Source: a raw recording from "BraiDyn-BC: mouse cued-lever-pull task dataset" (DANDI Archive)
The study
25 water-restricted, head-fixed mice trained over 15 sessions to pull a lever with the right forelimb within 1 s of a tone and hold it for water, during wide-field cortical imaging. The collection relates cortex-wide activity to movement and learning.

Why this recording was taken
It is one session of many (day 7; 68 of 127 trials rewarded), not chosen for what it shows. Awake female VG1-GC#122 (VGluT1-Cre::Ai162, 164 days) has GCaMP6s in excitatory neurons, imaged through intact skull: population calcium, not single cells. Olfactory bulbs top, visual cortex bottom, left hemisphere left. Left panel: blue-excited fluorescence, fixed contrast. Right: blue minus violet dF/F against each pixel's 25th percentile in the clip, -6.9% (black) to +38.7% (white); some blood-flow signal remains on vessels. Clip 0-59.4 s, 199 frames, nine raw frames averaged each (about 0.3 s); spatial scale not recorded; bleaching uncorrected. Tones: 3.9 s (pull too short), 8.5, 20.7, 31.2, 48.7 s (successful), 15.2, 26.5 s (missed). Water: 8.8, 20.9, 31.9, 48.9 s. Pulls and licks also occur outside rewarded trials, e.g. 38.1-38.5, 40.8-41.3, 55.7-56.5 s.

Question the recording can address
Does activity across dorsal cortex change around tones, pulls, licking and water, and if so where and when?

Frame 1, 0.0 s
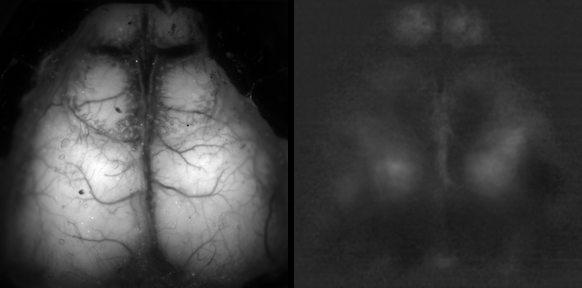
The dorsal cortex is at a low, patterned level of activity nearly 4 s before the first tone, with symmetric patches in both hemispheres modestly above baseline (about +9% at their centres). Each patch lies partway back in the hemisphere and extends forward and outward, probably along the hindlimb and forelimb somatosensory areas. The left has a tighter focus, the right a broader band. The clip opens on an uncued lever pull (0.0 s) and licking (from 0.1 s), so limb and mouth feedback is the nearest likely drive; spontaneous activity, which often engages both hemispheres through callosal and shared thalamic inputs, could add to it. The olfactory bulbs are also mildly raised, while frontal motor and most visual cortex sit near their own baselines.

The sensor is GCaMP6s in VGluT1-lineage excitatory neurons. Spiking and synaptic input raise calcium, which brightens the sensor within hundreds of milliseconds and decays more slowly, so each pixel sums many cell bodies and much neuropil. The raw fluorescence mainly shows expression and the overlying vessels; the strip along the midline venous sinus in the dF/F probably contains leftover blood-flow or motion signal.

In this task, auditory, motor, somatosensory and reward pathways must link a tone to a right-forelimb pull, whose main cortical control lies in the left hemisphere. The recording can test whether activity there becomes lateralised, or spreads across both hemispheres with pulling and licking.

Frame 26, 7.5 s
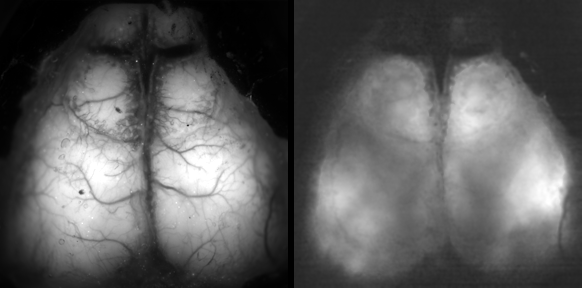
Much of the dorsal cortex is strongly co-active about 1 s before the second tone, so that tone cannot have caused it. Calcium was near baseline until 6.9 s, rose first in left visual cortex at 7.2 s, and by 7.5 s had spread across both hemispheres, most in frontal motor cortex and in lateral cortex around the whisker barrel field, where the right side leads (+35% against +27%). No pull or lick is recorded between 5.2 and 8.6 s and the load sensor reads only 0.4 of its session average, so a body movement is an unlikely cause. Shared thalamic or neuromodulatory drive fits better, though whisking is not recorded.

An earlier burst of similar strength in medial frontal and left barrel cortex (about +25%) came at 3.3 s, 0.6 s before the first tone and with the body equally quiet. Limb cortex took little part and fell well below baseline by 4.2 s. It then rose on both sides, above +10% by 5.1 s, as the mouse made its too-short pull (4.6-5.2 s) and licked, while the midline sinus flashed, so motion or blood flow adds to the start of that signal. Limb cortex was also raised at 0.3-1.5 s, just after the pull and licks that opened the clip. Limb activity thus follows limb and mouth use without needing water, whereas the frontal-barrel bursts arise in quiet spells.

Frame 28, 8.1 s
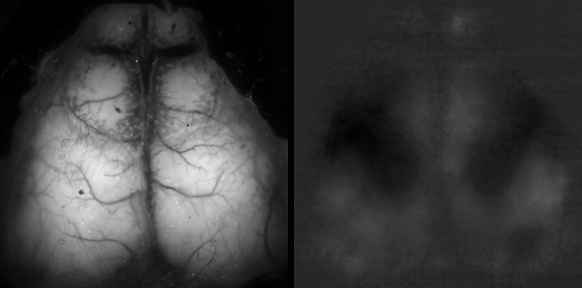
Cortex-wide activity collapses within about 0.6 s, ending the burst before the 8.5 s tone, so the tone cannot be what ended it. Excitatory calcium falls in both hemispheres at once, from about +18% to below +1% averaged over cortex, and raw fluorescence falls as steeply, so this is not merely a product of the violet subtraction. GCaMP6s itself takes about 0.4-0.5 s to lose half its signal in other mice [PMC4177405], so only a sharp drop in firing, to below the usual level in places, could let the signal fall this fast; motion or blood flow may steepen it. Loss of shared thalamic or neuromodulatory drive, recruited inhibition, or both are likely.

The limb somatosensory band, least engaged in the burst, now dips below its baseline on both sides, deepest toward the left forelimb or mouth area. That means less activity than usual there, not silence; leftover blood-flow signal could add to the dip. Barrel and medial frontal cortex remain slightly raised, from residual firing or sensor decay. The next tone therefore arrives soon after a low state, with limb cortex suppressed and, by the load sensor (0.4 of average over 6-8 s), the body already quiet.

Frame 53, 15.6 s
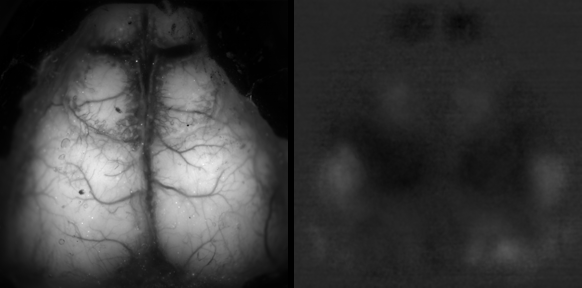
The successful trial begins in visual cortex and ends in limb cortex. At 8.4-8.7 s, around the tone (8.5 s) and the first pull and licks (8.6 s), posterior cortex on both sides jumps to about +30%, reaching into barrel cortex, while limb and mouth cortex stay suppressed. Sound, movement or arousal could drive this, and 0.3 s averaging cannot order them; the brain also shifts slightly, but far too little to make so broad a patch. At 9.0 s the midline sinus flashes, so motion or blood flow adds to the signal then. By 9.3 s limb cortex has rebounded to about +10%, with weaker frontal and waning posterior activity, while part of left barrel cortex lags. The response is not confined to the left hemisphere, despite a right-forelimb pull.

Activity then narrows: by 10.5 s posterior cortex falls below baseline, while limb somatosensory areas stay active on both sides, strengthening to about +15% at 12.6-12.9 s. The lever is pulled until 11.6 s and licked-for water until 12.7 s, so limb, mouth or postural feedback probably sustains this.

Limb activity fades by 14.4 s and sits below baseline at 15.6 s, 0.4 s into the missed tone. Barrel cortex and a right visual patch are modestly active, with no comparable cortex-wide response yet. One trial of each type, sampled at different delays, cannot show why this one was missed.

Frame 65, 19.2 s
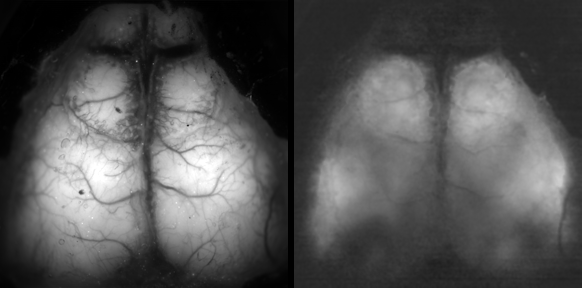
The frontal motor and barrel networks surge again on both sides at 19.2 s, 1.5 s before the next tone. This repeats the pattern at 7.5 s: limb cortex is less engaged and posterior cortex, probably visual, stays near baseline. The rise from a mostly below-baseline state takes only about 0.6 s, so shared thalamic or neuromodulatory drive probably recruits these areas together. No pull or lick is recorded after 16.9 s and the load sensor is low (0.4 of average), so a self-initiated body movement is unlikely; whisking is not recorded.

After the missed tone, visual patches were active on both sides at 16.2 s while limb cortex stayed suppressed, having dipped deepest at 15.9 s. The mouse then pulled and licked late (16.3-16.9 s), after the 1 s response window had closed, and broad activation began at 16.5 s; the midline sinus flashed with it, so motion or blood flow added to it. Activity then narrowed to limb somatosensory cortex by 17.4 s, nearly equal on the two sides, and faded by 18.6 s. That broad-then-limb sequence resembles the rewarded trial, so neither water nor a successful pull is needed to produce it. Pulling and licking are common to both, so limb and mouth movement with its sensory feedback is the likelier cause.

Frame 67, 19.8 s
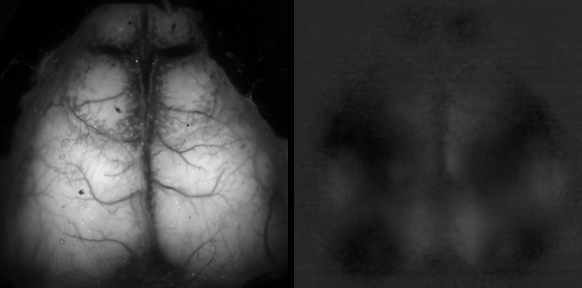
The third frontal-barrel burst shuts down on both sides within about 0.6 s, repeating the collapses at 3.9 and 8.1 s and again ending before the next tone (20.7 s). Raw fluorescence also dims, so excitatory calcium has probably fallen. A similar rise and fall three times outside the tones, each without a recorded pull or lick, suggests a recurring cortical state of quiet spells, probably set by shared thalamic or neuromodulatory drive and ended by its withdrawal or by recruited inhibition.

The shutdown is uneven. Frontal motor cortex loses much of its activity by 19.5 s and is near baseline by 19.8 s, whereas barrel cortex, a medial strip in the right hemisphere and paired posterior midline areas, probably retrosplenial, stay slightly raised. Residual firing could explain this, though the brightest barrel areas also had further to decay. The limb-mouth somatosensory band and lateral visual cortex drop below baseline on both sides, so activity there is probably lower than usual, although uncorrected blood-flow signal could contribute.

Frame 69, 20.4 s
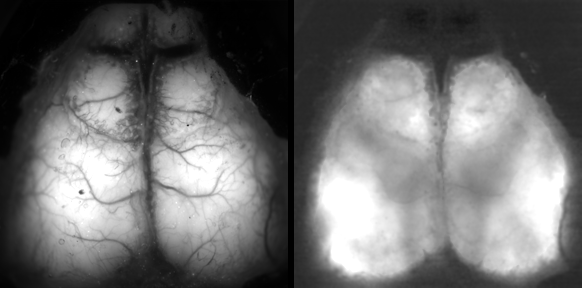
Nearly all dorsal cortex activates within one 0.3 s step, in the frame spanning 20.4-20.7 s, which contains the first pull and licks (20.6 s) and ends at the nominal tone. Raw fluorescence also brightens strongly and the olfactory bulbs stay low, so this is mainly a cortical calcium surge, though motion or blood flow may add to it. The movement was therefore under way by the tone, and its preparation or execution, with arousal, fits best; timing precision leaves a small tone contribution possible.

Posterolateral cortex, including barrel and probably lateral visual or auditory areas, responds most, above the top of the display scale in places and more extensively on the left, with paired medial frontal motor foci. Limb somatosensory cortex, more deeply suppressed at 20.1 s, also rises on both sides, to about +22%, but stays below its neighbours, so the left-hemisphere bias is not specific to forelimb cortex.

Probable retrosplenial cortex strengthened at 20.1 s while frontal and barrel activity faded, so residual firing or sensor decay alone, as suggested earlier, cannot explain its signal.

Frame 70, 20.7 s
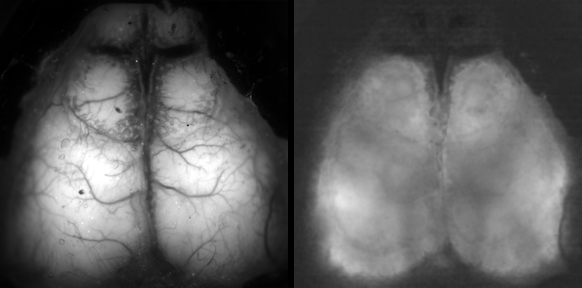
The cortex-wide surge is already subsiding, only one 0.3 s step after its peak, although nearly all dorsal cortex remains above its own baseline. Excitatory calcium falls in both hemispheres, from about +28% to +18%, most in posterior visual cortex and also in right lateral and frontal motor areas, and raw fluorescence falls by about a third of its rise. That is close to the fastest decline the sensor allows once firing stops (half-decay about 0.4-0.5 s in other GCaMP6s mice [PMC4177405]), so the surge was probably a brief, synchronous volley followed by a sharp cut in firing, through recruited inhibition or loss of shared drive. Motion or blood flow may have exaggerated the peak, as the midline sinus edge now stands out.

Left posterolateral cortex, around the barrel field, keeps the strongest focus, so its drive or residual calcium outlasts the rest. Limb somatosensory cortex declines as well instead of catching up, so its earlier "lag" looks more like weaker recruitment than delay.

The peak and this decline nominally precede water at 20.9 s, so water is an unlikely trigger. The pull and licks that began at 20.6 s are the closest recorded events; with frame averaging, the tone's role remains unresolved.

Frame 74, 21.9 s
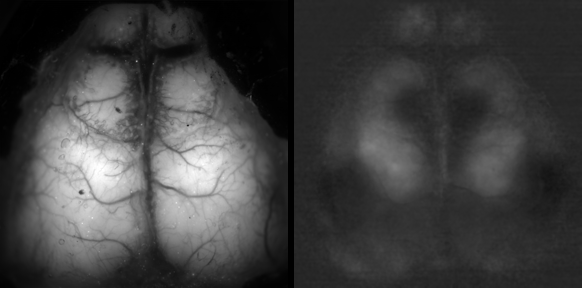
Cortical activity narrows to limb somatosensory cortex, as it has after each earlier lever pull. Left barrel cortex loses its dominance by 21.0 s, just after water, while a probable hindlimb focus holds its level. A more lateral focus, probably forelimb, then stands out by 21.6 s. Both hemispheres take part, the left slightly more. The right forelimb pulls until 21.4 s and licking continues, so forelimb feedback may add to the left side, but mouth, limb or postural feedback on both sides is needed for the rest.

By 21.9 s barrel cortex has fallen below baseline on both sides, medial frontal cortex is back to about baseline, and limb cortex itself is fading slowly. Its sharp posterior border suggests sustained local drive, probably thalamic, with firing cut elsewhere, rather than uniform sensor decay. Limb excitation was weaker than its neighbours' at the peak but lasts longer.

The midline sinus brightens at 21.0 s and then fades, as it did after the earlier pulls, so blood flow or motion probably added to the early signal. The olfactory bulbs rise late; sniffing could explain this, but is not shown.

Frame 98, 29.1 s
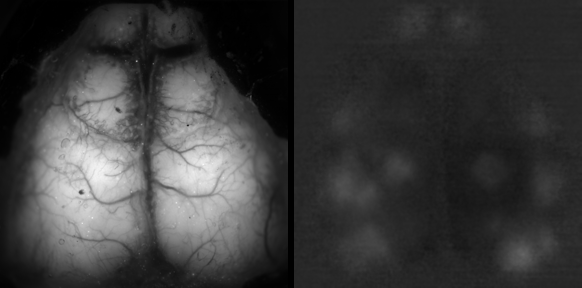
Cortex passes through another full cycle, with the missed tone falling within it. Limb somatosensory cortex regains strength by 23.1 s, concentrates in probable hindlimb areas at about +15% by 23.7 s and persists at 24.3 s. The load sensor records the clip's strongest body movement then (2.2 times average over 22-24 s), with licking to 23.8 s, so renewed thalamic drive from limb or postural feedback fits better than slow sensor decay. By 25.5 s most of cortex is below baseline, with weak limb residue, stronger on the right.

Medial frontal, barrel and probable retrosplenial cortex become active at 26.1-26.4 s, just before the tone, and are stronger at 26.7 s while limb cortex is suppressed. This pattern began without the tone, so it need not be a tone response. The mouse then licks without a recorded pull (27.2-27.7 s): activity broadens, strongest in barrel and posterior visual cortex, the midline sinus flashes at 27.6 s, and limb cortex reaches about +11% by 27.9-28.2 s as the rest fades. Licking, or movement that goes with it, can therefore evoke the limb phase without water or a lever pull.

By 29.1 s only weak barrel, hindlimb and visual foci remain, as shared drive probably wanes and local inputs persist.

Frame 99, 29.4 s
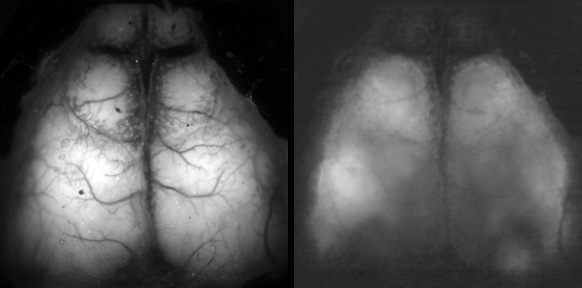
The frontal motor and lateral barrel networks ignite together in both hemispheres within one 0.3 s step, 1.8 s before the next tone, so that tone cannot be the cause. This is the fourth clear burst of this kind, after 3.3, 7.5 and 19.2 s. It is strongest in left barrel cortex, whereas the right led at 7.5 s, so the side bias is not fixed.

Such a rapid rise in a slow sensor implies near-synchronous firing, probably from shared thalamic or neuromodulatory drive. No pull or lick is recorded since 27.7 s and the load sensor is low (0.5 of average), as in the earlier bursts, so body movement is an unlikely trigger; whisking or a change of arousal is not recorded. The midline sinus, which flashes with pulls and licks, stays dark and the olfactory bulbs do not join, which argues against motion or a uniform optical change.

Left barrel cortex was already weakly active at 29.1 s, but so was the hindlimb focus, which now rises less; prior activity alone therefore does not predict recruitment. Most posterior cortex stays near baseline, apart from a persisting right visual patch.

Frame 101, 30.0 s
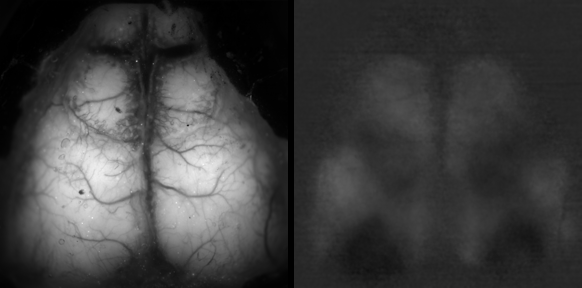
The fourth frontal-barrel burst shuts down in both hemispheres, 1.2 s before the next tone, so like the earlier ones it needs no tone to end it. The fall is uneven in time: excitatory calcium declines modestly by 29.7 s, then most of the remaining signal disappears by 30.0 s. Passive sensor decay should be steepest at first, so firing probably continued into 29.7 s and was then cut by withdrawn shared drive or recruited inhibition. Raw fluorescence also dims, though blood flow or motion could exaggerate the steepness.

Barrel cortex outlasts the rest on both sides, more strongly on the left, with weak activity left in frontal motor and probable retrosplenial cortex. Limb somatosensory cortex returns to around baseline. The deepest dips are now in paired visual areas, and the right visual patch has gone. Limb cortex is so far not the most suppressed area after this burst, and visual cortex probably loses drive separately.

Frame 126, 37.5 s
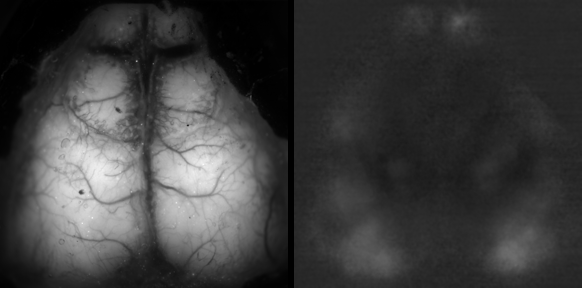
The successful trial turns deep sensorimotor suppression into broad excitation, then sustained limb activity. From 30.3 s limb, mouth and adjoining frontal and barrel cortex sink far below baseline on both sides, reaching the floor of the display by 30.6-30.9 s; at 31.2 s, nominally at the tone, the dip remains, more extensive on the left, while retrosplenial and right visual areas are raised. The suppression thus follows the 29.4 s burst and precedes the tone, with the body quiet (load 0.4 of average). Recruited inhibition or lost thalamic drive is likely, though blood flow or motion may deepen it; in other mice, motor cortex is inhibited and body movement declines before self-initiated lever pulls [PMC9671502].

Licking starts at 31.5 s and the pull at 31.8 s. By 32.4 s, 0.5 s after water, most of cortex is active, strongest in limb areas on both sides (nearly +20%). Pull, reward and licking overlap, and the bright midline sinus suggests added blood flow or motion. Activity narrows to limb cortex by 33.6 s and weakens by 34.5 s, but the right side strengthens again at 36.3 s. Pulling (to 36.2 s) and licking (to 36.6 s) continue almost throughout, so ongoing limb and mouth feedback probably renews the drive.

By 37.5 s limb activity has nearly gone, leaving paired visual patches and the olfactory bulbs, 0.6 s before the next listed pull.

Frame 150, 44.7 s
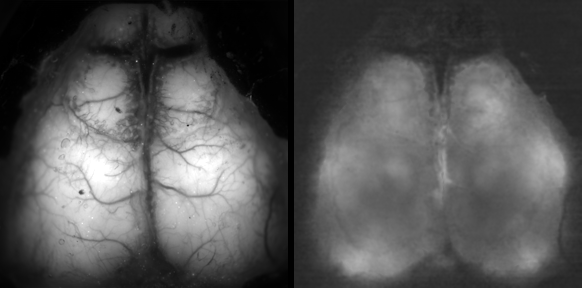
The cortex reaches another near-global activation at 44.7 s, 4 s before the next tone and nearly 13 s after water, so neither is needed to produce it; it coincides with an uncued, unrewarded pull and lick bout (44.3-45.2 s). At 43.5 s, before the pull, frontal motor, barrel and posterior cortex are already active while limb cortex is at or below baseline, lowest on the left. Frontal and barrel activity peaks at 44.4 s, about +20%, and by 44.7 s limb cortex has joined, at about +15%. Recruitment thus repeats the suppression-to-broad sequence seen around rewarded trials, so pulling and licking are the likely common cause. Raw fluorescence rises too, but the bright midline sinus suggests added blood flow or motion.

The two earlier pull and lick bouts are weaker. Just after the first, at 38.7 s, limb cortex on both sides and left barrel cortex are modestly active; during the second, at 41.1 s, frontal motor and left barrel cortex dominate, and limb cortex follows at 41.4 s. Each pull is thus followed by some limb activity, and a different movement mix could explain the varying strength. By 42.3 s most cortex is below baseline, except paired probable hindlimb foci.

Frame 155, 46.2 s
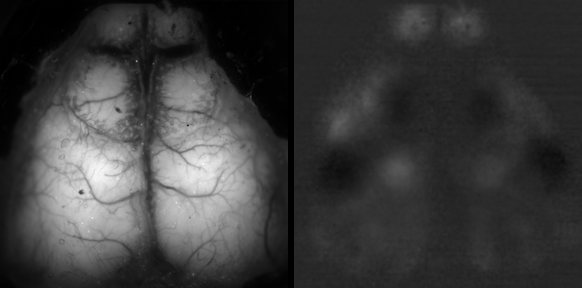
The cortex again ends a near-global activation by narrowing to limb somatosensory areas, this time far from any tone or water but around a pull and lick bout (to 45.2 s), so movement without cue or reward suffices for this sequence. At 45.0 s a probable left hindlimb focus and a broader right limb band strengthen while the right frontal focus fades, so limb cortex receives fresh drive rather than simply decaying more slowly. Limb, mouth or postural feedback through thalamus fits well, as the lever and lick sensors are active just then. The midline sinus fades by 45.3 s, so the later limb signal depends less on blood flow or motion.

Frontal motor and barrel cortex, prominent in the surge, then drop below baseline, left barrel first and both sides by 46.2 s. Recruited inhibition or lost drive could explain this, with residual blood-flow signal deepening it. Weak activity remains in the left hindlimb focus and anterolateral, probably mouth-related, cortex. Both olfactory bulbs rise progressively from 45.6 s, again late after a surge and a lick bout; altered sniffing is one possibility.

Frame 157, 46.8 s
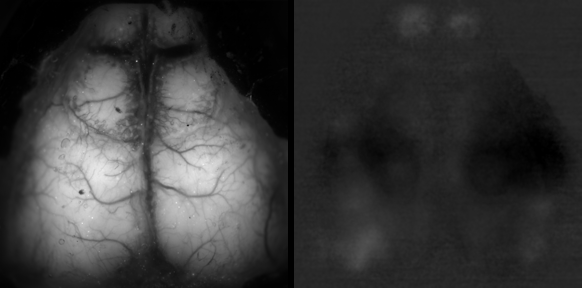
Limb somatosensory cortex now loses its post-surge activity and joins the suppressed territory, about 1.9 s before the next tone. The left hindlimb focus weakens by 46.5 s and both hindlimb areas are below baseline by 46.8 s, while the mouth-related band fades too. The low state spreads inward from barrel cortex, reaching further on the right, where it includes lateral frontal cortex. Medial frontal cortex has meanwhile recovered toward baseline, so this is not a uniform loss of drive: sensorimotor areas probably lose thalamic input or recruit inhibition at different times. Increased blood flow roughly 2 s after the surge could deepen the dips if incompletely corrected.

Visual cortex moves the opposite way. A left patch behind barrel cortex appears at 46.5 s, then the strongest activity lies further back, with a weaker right counterpart. Spontaneous or visual drive could explain this, but two steps cannot establish a travelling wave. The olfactory bulbs are fading slightly, so their late rise was transient.

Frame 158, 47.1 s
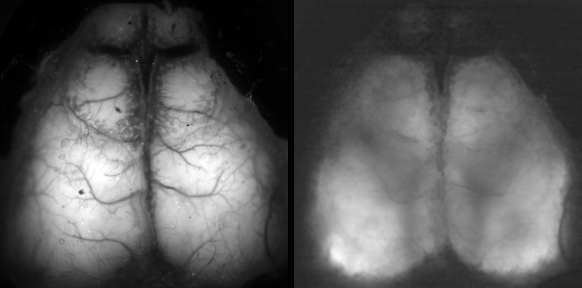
Excitatory neurons across nearly all dorsal cortex activate within one 0.3 s step, 1.6 s before the next tone, so neither that tone nor its water can be the cause. Posterior visual and adjoining barrel cortex respond most on both sides, with a peak at the left posterolateral margin; medial frontal motor cortex joins more moderately. Limb somatosensory cortex climbs out of suppression but stays the least active, its starting deficit explaining only part of the gap.

So abrupt a rise in a slow sensor implies near-synchronous firing, probably from shared thalamic or neuromodulatory drive. Visual cortex was already weakly active and may have been primed, but simultaneous frontal recruitment argues against simple spread from it. Raw fluorescence brightens while the midline sinus stays dark and the olfactory bulbs lose signal, favouring cortical calcium, though motion could sharpen the edge focus.

The surge resembles that at 20.4 s in pattern but not in setting: no pull or lick is recorded between 45.2 and 48.7 s, and the load sensor is low (0.4 of average). Neither a tone nor a recorded movement is therefore needed for such a pattern, although this cannot exclude a contribution from either then.

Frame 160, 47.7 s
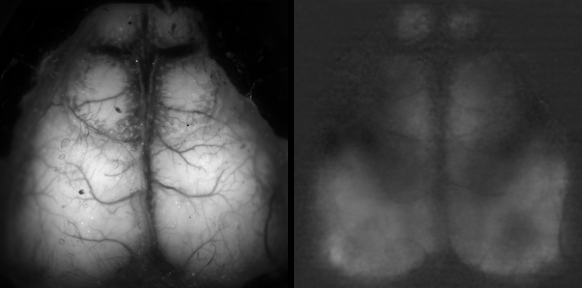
The cortex-wide surge shuts down in both hemispheres about 1 s before the next tone. Excitatory calcium falls only modestly by 47.4 s, mainly in posterior cortex, while medial frontal cortex holds its level; most of the remaining signal then goes within the next 0.3 s step. As at 30.0 s, this delayed drop suggests that firing continued before recruited inhibition or lost shared drive cut it, though blood flow or motion could exaggerate the steepness.

Visual and adjoining barrel cortex stay moderately active on both sides, with the left posterolateral focus persisting, while part of right visual cortex fades further. Residual calcium from the stronger response could explain much of this. Limb cortex returns close to baseline, and the left mouth-related area dips below it. Limb activity has not outlasted the surge here, unlike after the surge at 20.4 s, which came with a pull and licks; the absence of limb and mouth feedback may be why.

The olfactory bulbs rise slightly by 47.4 s and hold that level as cortex falls, so their drive is at least partly separate; altered sniffing is possible.

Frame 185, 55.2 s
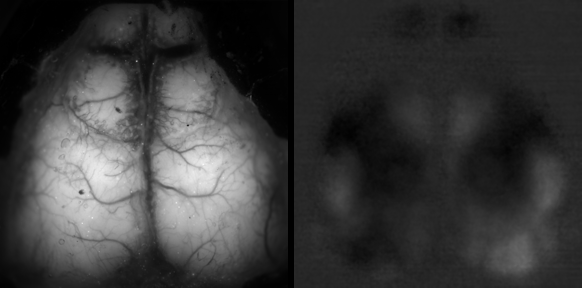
The rewarded trial turns deep suppression into sustained limb-cortex excitation, then the system swings back to its frontal-barrel state just before another pull. After the 47.1 s surge, limb, mouth and frontal cortex sink to the floor of the display on both sides at 48.3-48.6 s, just before the tone and pull (both 48.7 s). At 48.9 s, nominally with the water, most of cortex is near baseline and the midline sinus lights up; it peaks at 49.2 s and is nearly dark by 50.7 s. It has done this at the other pulls but not in the quiet surges, so movement, or blood flow tied to it, is the likelier source. By 49.5-50.1 s limb somatosensory cortex is strongly active on both sides, slightly more on the left, while barrel cortex is suppressed. This is fresh recruitment out of suppression; pull, licking and posture all remain candidates. Pulling continues to 52.2 s and licking to 51.8 s, and limb activity persists at 52.8 s on both sides, with a left, probably hindlimb, focus, and has nearly gone by 54.0 s.

By 55.2 s limb and mouth areas are deeply suppressed on both sides, while medial frontal, barrel and right visual areas are active. The next listed pull comes 0.5 s later. Limb suppression has preceded most pulls in this clip, so preparation or pre-movement stillness is plausible, though the state also occurs away from pulls. The olfactory bulbs, raised through 52.8 s, now dip.

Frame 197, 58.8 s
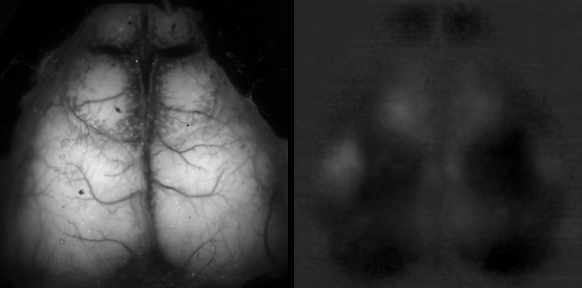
The cortex runs a full cycle around the pull and lick bout at 55.7-56.5 s, without tone or water: frontal-barrel state, broad excitation, limb activity, then suppression again. At 55.8 s barrel cortex, most on the left, leads with lateral visual areas while limb cortex lags. By 56.4 s left limb and frontal areas have joined. The left bias fits the right-forelimb pull but extends beyond forelimb cortex. The midline sinus shows sharp edges and clears within about 0.6 s, so motion probably contributed more than slow blood flow.

By 57.0 s activity narrows to limb cortex on both sides, slightly stronger on the left, and has nearly gone by 57.6 s. After rewarded trials it lasted several seconds, but there the mouse also pulled or licked for about 3-5 s instead of 0.8 s, so longer limb and mouth use, more than water itself, may extend limb drive; few trials are available.

Barrel and medial frontal foci return by 58.2 s, implying renewed drive, and become left-dominant by 58.8 s as limb cortex, especially right, and both visual areas sink below baseline. The olfactory bulbs rise only between these active states.

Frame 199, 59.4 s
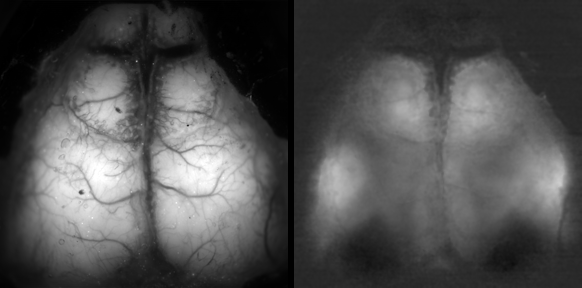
Frontal motor and barrel networks ignite again in both hemispheres within one 0.3 s step, more than 10 s after the last tone and water, so neither is an immediate trigger. The left bias at 58.8 s does not set the outcome: by 59.1 s both frontal areas are equally active and right lateral barrel cortex is marginally brightest. Such near-synchronous excitation probably reflects shared thalamic or neuromodulatory drive. No pull or lick is recorded after 56.5 s and the load sensor is low (0.5 of average), as in the earlier bursts, so body movement is unlikely, though whisking is not recorded.

Limb cortex also climbs above baseline, with the larger rise on the right, so its lower level there partly reflects deep prior suppression. Visual cortex stays below baseline, unlike at 47.1 s, so these surges recruit different networks. The dark midline sinus favours calcium, though motion could exaggerate the right margin.

By 59.4 s frontal activity fades while barrel cortex holds up better; the clip ends before any collapse. Across the clip, frontal-barrel bursts belong to quiet spells, whereas broad-then-limb activity accompanies pulls and licks whether or not they are cued or rewarded; separating tone, movement and reward needs averages over many trials.

